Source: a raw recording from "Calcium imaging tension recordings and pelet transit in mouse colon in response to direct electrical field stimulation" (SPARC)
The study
The authors electrically stimulate colon excised from adult mice, flushed of contents and perfused with oxygenated Krebs-Ringer's at 35 degrees, to determine the effects on motility. They record tension, pellet transit, and calcium in interstitial cells of Cajal (ICC), cholinergic neurons and nitrergic neurons.

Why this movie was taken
It is one of many recordings in the calcium-imaging part, and was not chosen for what it shows. GCaMP6f is expressed in Kit-positive ICC; grey is GCaMP, brighter when calcium rises. The middle colon is filmed in widefield while the proximal colon is stimulated (20 Hz, 10 s). The file name reads 20x and "Mp90", probably a male aged 90 days. It gives no clear stimulus onset, so frames cannot be securely assigned to before, during or after. There are 479 frames, each the mean of 5 raw frames, about 0.3 s apart, from 0 to about 143 s if 0.060 means seconds per raw frame. Averaging may blunt brief events. Scale is uncertain. Movement and bleaching are not corrected, so brightness can also change through tissue shift or focus. One contrast (gamma 0.8) is used throughout.

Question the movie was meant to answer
Does calcium activity in ICC of the middle colon change when the proximal colon is stimulated, and if so when, where and how?

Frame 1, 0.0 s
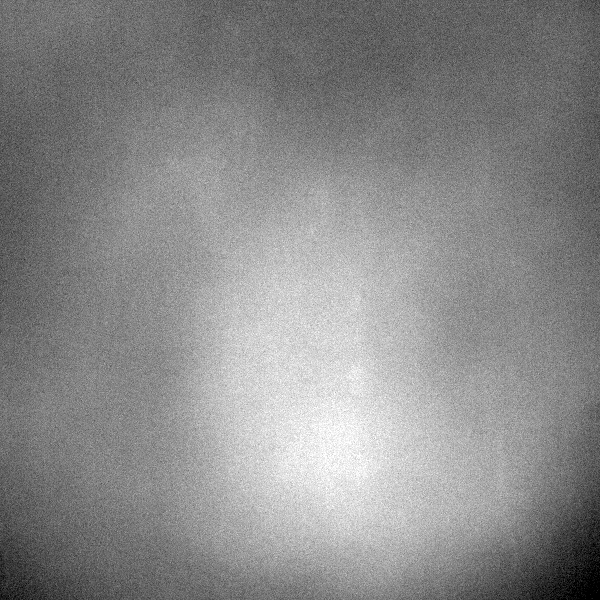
The tissue is the muscular wall of the mouse middle colon, where Kit-positive interstitial cells of Cajal (ICC) lie among smooth muscle fibres and around the myenteric plexus. In work on mouse colon, ICC release calcium from the endoplasmic reticulum, which opens the chloride channel ANO1. The resulting depolarization spreads through gap junctions to smooth muscle and favours contraction. Cholinergic motor neurons generally enhance this release, while nitric oxide suppresses it through cGMP signalling. Because the electrodes drive the proximal colon, any neural effect here would have to arrive along enteric pathways, as descending excitation, inhibition or one followed by the other, and a travelling contraction could also change activity.

At this moment the ICC give a broad, diffuse GCaMP6f signal, strongest in one region with a few faint spots along its flank. Those spots may be cell bodies or short stretches of process, but no ICC network or individual cell is resolved. The brighter region could contain more ICC or higher calcium, yet out-of-focus fluorescence from a thick, curved wall and uneven illumination would look similar. A single frame cannot separate resting from active ICC, so this is a starting reference and not a proven unstimulated baseline.

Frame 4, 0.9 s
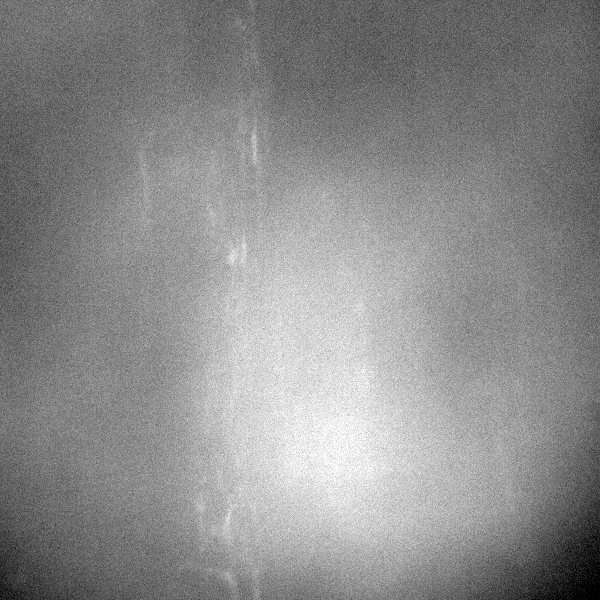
A group of ICC comes into view together, more probably because the moving wall brings them into focus than because their calcium rises. Thin, parallel processes with a few brighter short segments emerge in a narrow strip beside the brightest tissue, barely visible at 0.6 s and distinct along much of the strip by 0.9 s. Their slender, aligned shape suggests intramuscular ICC running with a muscle bundle, although the layer is not identified. The whole strip sharpens from blur into fine lines within about 0.3 s, branches included, and the faint flank spots shift at the same time, as expected when a small movement of a curved wall carries one strip into the focal plane.

A shared calcium transient remains possible: ICC joined by gap junctions, or driven by a common neural input, could brighten almost together as each cell releases stored calcium. Nothing here shows such a transient, and no direction of spread can be read at this frame rate. The diffuse signal elsewhere hardly changes, so this is not a general rise. Nothing yet ties the event to stimulation.

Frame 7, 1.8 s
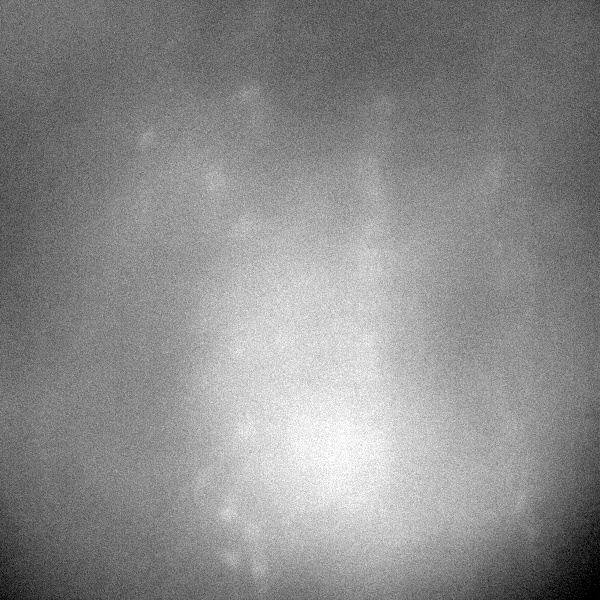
The muscle wall is moving and carrying its ICC through the focal plane, which explains their changing appearance better than a calcium transient would. The thin processes give way to compact, sharp spots, probably cell bodies or thick process segments, by 1.2 to 1.5 s. A second strip of fine, parallel processes also appears across the brightest tissue. By 1.8 s the same spots, in the same arrangement, are round and blurred and the processes are lost, as defocus predicts. Calcium falling in place would dim the cells without rounding them.

The spots also drift together along the fibre axis, farther at one end of the strip than the other, so the wall is probably stretching or tilting as well as shifting in depth. Smooth muscle contracting or relaxing, here or nearby, could do this, but passive pull or perfusion could too. The second strip might include a real calcium rise, though the movement hides it, and no stimulus can be assigned.

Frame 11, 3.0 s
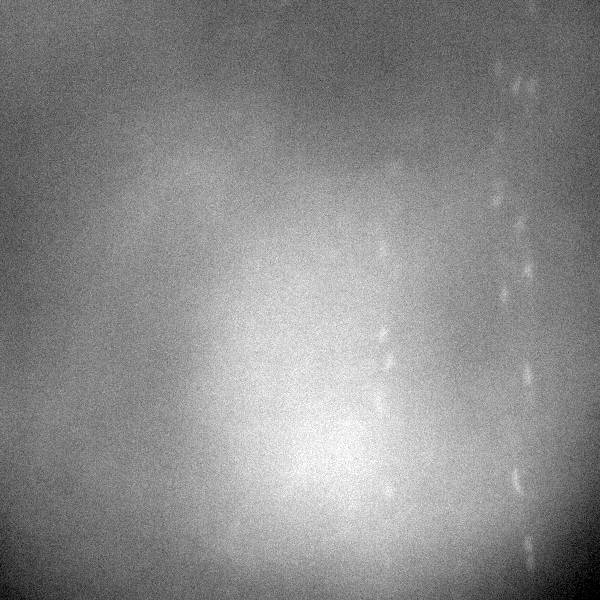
The ICC now in view are appearing strip by strip across the wall, either as a wave of calcium rises or as the moving wall carries successive strips through focus. The first strip re-sharpens briefly at 2.1 s and is gone by 2.4 s. The middle strip is clear from 2.1 to 2.7 s and fading by 3.0 s, while the farthest strip, which emerged at 2.1 s, still shows discrete spots.

Spots drift together along the fibres, farther in the middle strip than the far one, and slow towards 3.0 s. This suggests a muscle movement, active or passive, that is settling. Streaks shorten into spots as drift slows, so some earlier "processes" may be ICC bodies or short segments smeared by motion.

The middle spots now dim without obviously rounding, unlike the earlier defocus. That reopens the possibility of falling calcium, with spread between coupled ICC as one guess, but a tilting wall remains at least as likely. The diffuse signal barely changes, and no link to stimulation can be made.

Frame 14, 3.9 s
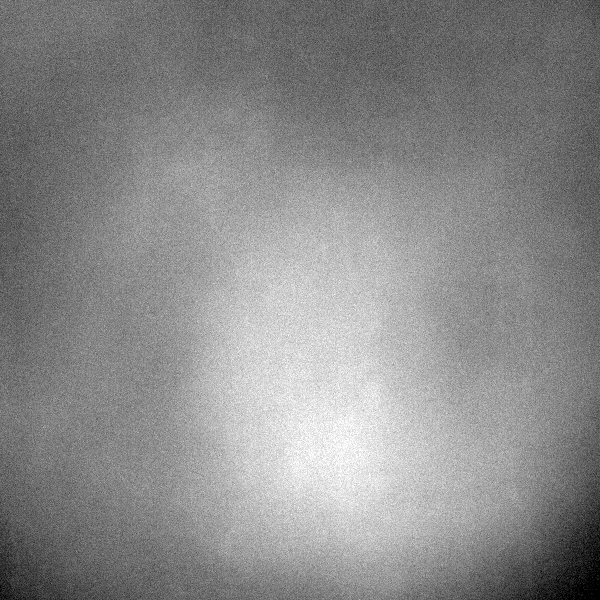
The ICC in both remaining strips fade from view almost together, either because calcium falls across the group or because the wall leaves focus. The middle cells, already dimming, and the sharp far cells are both much fainter by 3.3 s, barely traceable by 3.6 s and unresolved by 3.9 s. This shared loss weakens the idea of a wave ending strip by strip, since the far strip does not outlast the middle one by long.

Drift along the fibres is now slight, so sideways sliding cannot explain the loss. Sub-second clearance of cytosolic calcium, by reuptake into stores and extrusion, could produce such dimming in place. But a soft, broad patch persists where the middle spots were, as defocus would leave, so movement in depth remains at least as likely.

The diffuse signal holds nearly steady, which suggests no large tissue-wide calcium change, though out-of-focus light could mask a fall in a few cells. Nitrergic suppression is possible, but nothing here shows it.

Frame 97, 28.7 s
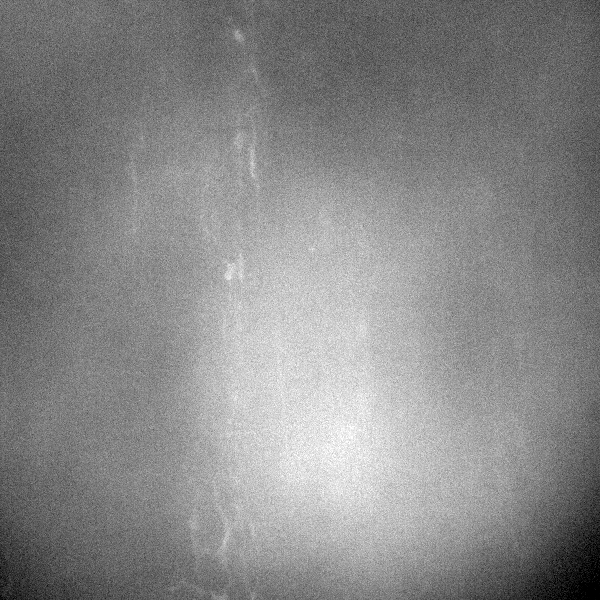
The middle colon is undergoing a rhythmic movement of about 4 s per cycle that brings its ICC into view in a repeating order. The first strip is visible at 24.8 s, the middle strip by 25.4 s and the far strip clearly by 25.7 s. All have faded by about 27.2 s, and the first returns at 28.7 s. The first cycle ran in the same order, so the movement I called settling at 3.0 s was only one phase of this rhythm, and the fading at 3.9 s was not lasting suppression.

The middle and far strips show fine processes first, then compact spots that blur, which fits a curved wall sweeping its ICC layers through focus. Slow-wave-driven muscle contraction could set this pace, far faster than colonic motor complexes, though pulsatile perfusion is an alternative. A calcium wave crossing the ICC may accompany it but remains unproven. The nearly unchanged diffuse signal gives no sign of a sustained calcium shift or stimulus response.

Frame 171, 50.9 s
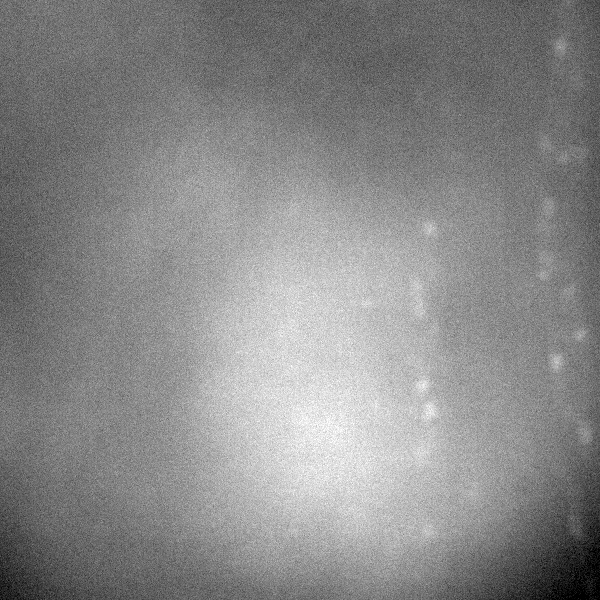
The middle colon first stops sliding and then is pulled abruptly sideways, the pattern expected of neural inhibition followed by an evoked contraction. Until about 36 s the ICC slide along their fibres and rock sideways with each cycle. From about 37 to 49 s that sliding falls to roughly a fifth or less, yet the strips still pass through focus about every 4.2 s, so only part of the wall's movement is silenced. In companion recordings of nitrergic and cholinergic neurons whose names carry the same timing, neurons light up over these same frames, and the wall in the nitrergic one also falls still. This is therefore probably the 10 s stimulus; the labels, which give it 12 s, may run slow.

At about 49.1 s, as the companions' neuronal responses fall, the wall here is pulled across the fibres; by 50.9 s the middle and far strips lie about one eighth of the field from their 47 s place, at nearly the same spacing. In mouse colon, contraction evoked by proximal stimulation often begins just after it stops [PMC11937701].

The ICC do not dim during the quiet period. Recognizable bodies are as bright as in earlier cycles or slightly brighter, which reduced motion smear, focus or calcium could explain. The diffuse signal rises about 3% during the pull, too closely tied to movement to count as ICC calcium.

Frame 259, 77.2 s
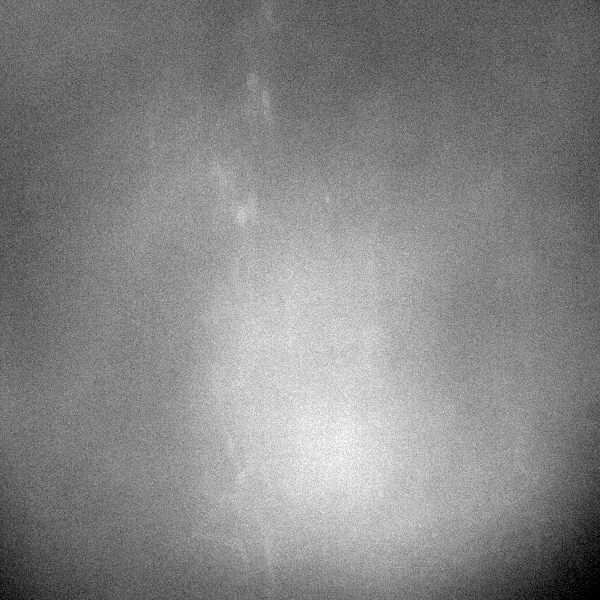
The colon wall completes a large contraction-like displacement and then relaxes, mostly within about 10 s. The sideways pull peaks near 54 s, when the middle strip lies nearly one fifth of the field from its place at 48 s and has also moved along the fibres; by about 62 s most of this is recovered, and by 77.2 s the strip is close to where it lay before about 36 s. The strips keep nearly the same spacing, so the tissue between them has not visibly shortened crosswise and the muscle doing the pulling probably lies largely elsewhere. An evoked contraction after the probable stimulus is the likeliest cause, though a spontaneous one would look alike.

The diffuse signal climbs about 6% above its level at 48 s, peaks with the displacement near 53 to 54 s and falls back by 60 s. Calcium rising in out-of-focus ICC could contribute, but thicker or displaced tissue would do the same, and the cells in focus show no matching rise.

The roughly 4 s rhythm continues throughout. Each strip passes from fine, wavy processes to compact spots before fading; the first leads at 73.3 s, the others follow by 73.9 s, and the first begins to return at about 77 s. A wall sweeping through focus explains this better than a calcium wave, which would not replace one set of structures with another. The branching lines are probably real ICC processes, although fast sliding smears some cells into streaks.

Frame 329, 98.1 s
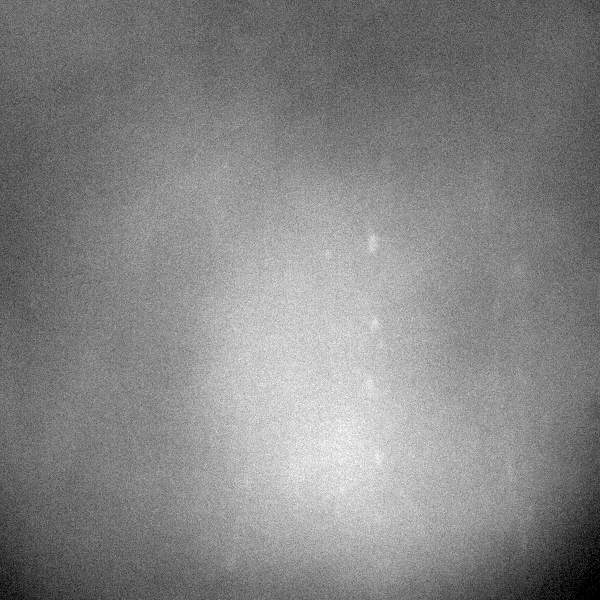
The middle colon keeps cycling its ICC through focus with no lasting change in them, but the rhythm quickens slightly, from about 4.0 to 3.7 s, and the strips come in more nearly together. The middle strip follows the first by about 0.6 s at the start of this period and 0.3 to 0.4 s near its end, so the wall's tilt or the timing of its movement is changing. Such gradual change suits a muscle rhythm better than a fixed-rate pump. The sideways position is almost that of 77.2 s. The first strip begins to return at 95.7 s, all three show by 96.3 s, and branching processes at 96.6 s give way to spots. By 98.1 s only the middle strip's spots remain clear.

A small spot beside the middle strip, probably fixed to the wall, stays faintly visible while the strips are lost at 94.8 to 95.1 s. It moves back along the fibres as they return, and by 98.1 s lies near the opposite end of its travel again. The strips' visibility therefore tracks wall position, further favouring movement through focus over synchronized calcium release. One middle cell is more compact and conspicuous than at 94.2 s while its neighbours dim, but the two phases are not exactly matched, so independent calcium firing is only a guess. No sustained ICC response is evident.

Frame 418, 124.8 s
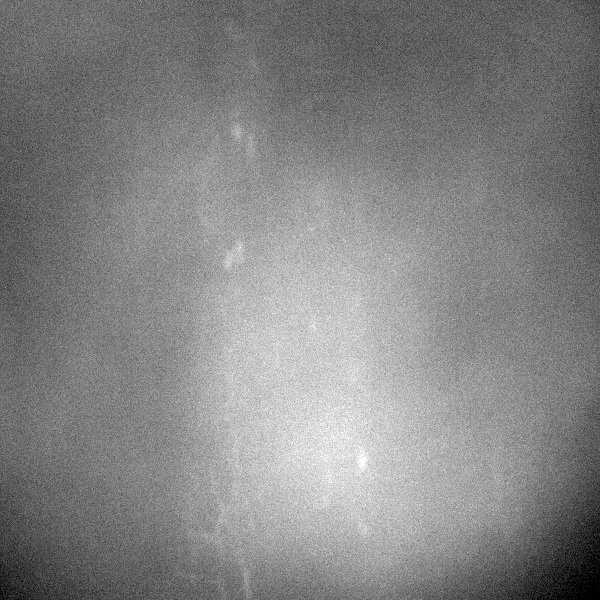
The wall of the middle colon loses some of its orderly sequence and then regains it, while its ICC show no lasting change. From about 103 to 111 s the first strip never sharpens fully: its best contrast falls by roughly a third and it lingers dimly out of step, while the middle and far strips keep cycling at 3.6 to 3.9 s with undiminished cells. By 113 s the first strip is sharp again. A local change in tilt explains this best, because the first strip recovers within a few cycles; lower calcium in those cells is possible but unsupported.

The ends of one later cycle, 120.9 and 124.8 s, make a near phase-matched test: the same paired bodies and branching processes of the first strip return, beside the same bright cell low in the middle strip, with only slight differences in brightness. Such repetition favours wall movement through focus over independent calcium firing. Drifting phase between strips suits slow waves in muscle better than one fixed pulsed driver.

One far-strip process stays slender as it dims from 123.3 to 124.2 s, outlasting most neighbours. Falling calcium could do this, but so could slow loss of focus.

The middle strip lies about one thirtieth of the field farther toward the first strip's side than at 98.1 s, and the far strip has moved similarly, probably by slow muscle relaxation or passive drift. No sustained ICC response is evident.

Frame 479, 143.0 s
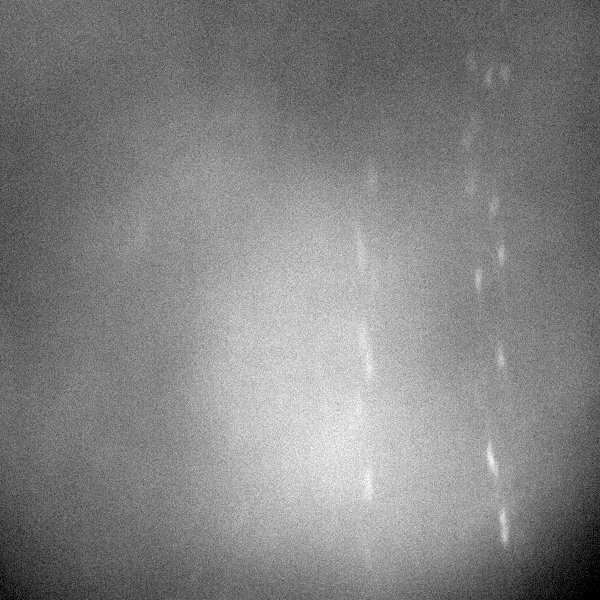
The middle colon ends the recording in the same roughly 4 s movement, with no calcium response in its ICC that can be separated from it. After about a second with almost no ICC in view, the first strip returns at 141.2 s as a streak. Its paired bodies and branching processes follow at 141.5 s, and all three strips are sharp by 142.1 s. The ICC resolve best as their travel along the fibres reverses, around 142.1 to 142.4 s; by 143.0 s they are sliding back, the first strip nearly lost and the far one clearest. Reversing travel with ordered loss of focus fits a wall cycled by slow-wave contraction, with pulsed perfusion less likely because the rhythm's period and phase between strips have not stayed fixed.

The paired bodies are almost where they were sideways at 124.8 s, so the slow drift has probably stopped. The diffuse signal now swings by about 4% with each cycle, so even its changes follow the wall; its slow decline over the recording suggests bleaching or slow loss of focus more than falling calcium. A brief or local calcium change could be hidden by movement and averaging.

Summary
In mouse colon, ICC release stored calcium, which opens ANO1 chloride channels; the depolarization spreads to smooth muscle. Enteric nerves can enhance or suppress this. Here the middle-colon ICC were dominated by wall movement. Three strips of ICC, aligned with the muscle fibres, came into and left focus about every 4 s, usually in the same order, showing branching processes and then compact bodies, while sliding along the fibres. From about 37 to 49 s the sliding almost stopped although the passage through focus continued. At about 49.1 s the wall was pulled sideways, reaching nearly one fifth of the field near 54 s and largely recovering by 62 s. The rhythm outlasted this, slowly changing its period and the lag between strips, and the first strip sharpened poorly from 103 to 111 s. The diffuse GCaMP6f signal rose about 6% with the pull, swung by a few percent with each cycle, and fell 7 to 8% over the recording.

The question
The movie gives a probable mechanical answer but no clear calcium answer. In three companion neuron recordings whose names carry the same timing, neurons light up from about 37 s, and in two they fade sharply at 49 s, on these labels; this is probably the 10 s stimulus here too. In closely related work it was given 30 s into two-minute videos [PMC11937701], which would make the true frame interval about 0.25 s and the labels about a fifth too long. Over those frames the wall here stopped sliding, and contraction followed at the end. ICC did not dim: recognizable bodies in the middle and far strips were about 15 to 20% brighter above background than in earlier cycles, near the top of their usual range, but only three cycles were available and focus or stillness could account for it. Neither excitation nor inhibition of ICC calcium is therefore shown or excluded. The kymograph's empty stretch, about 38 to 62 s, is not ICC inhibition: the far strip lay first on one side of the sampled line and then on the other.

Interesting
1. Sliding stops while passage through focus continues. Nitrergic inhibition may silence one muscle layer or one kind of contraction and spare another; in a companion movie the wall falls still while nitrergic neurons are active. I am confident of the stillness, moderately confident of its link to stimulation, and guessing at nitric oxide. Repeating it with tetrodotoxin and with L-NNA would test this.

2. The wall is pulled sideways as the probable stimulus ends. Contraction evoked from the proximal colon often begins just after stimulation stops [PMC11937701], so this is probably evoked motility, though one recording cannot exclude coincidence. Aligning it with the stimulus log and tension, with sham trials, would decide.

3. The roughly 4 s rhythm is near the 15 per minute of calcium events in submucosal ICC of mouse colon [PMC7806270]; if the labels run long it is nearer 18 per minute. Its period and phase wander, and in two other Kit recordings a similar rhythm quickened after the contraction, which favours slow waves over a fixed pump without proving them. Stopping the pump, then blocking L-type channels with nicardipine, would separate them.

4. Branching processes and compact bodies appear at different phases, so different ICC layers or classes may pass through focus. I am moderately confident about depth, unsure about classes. Z-stacks with Kit staining, and reporter-negative controls for the diffuse glow, would test this.

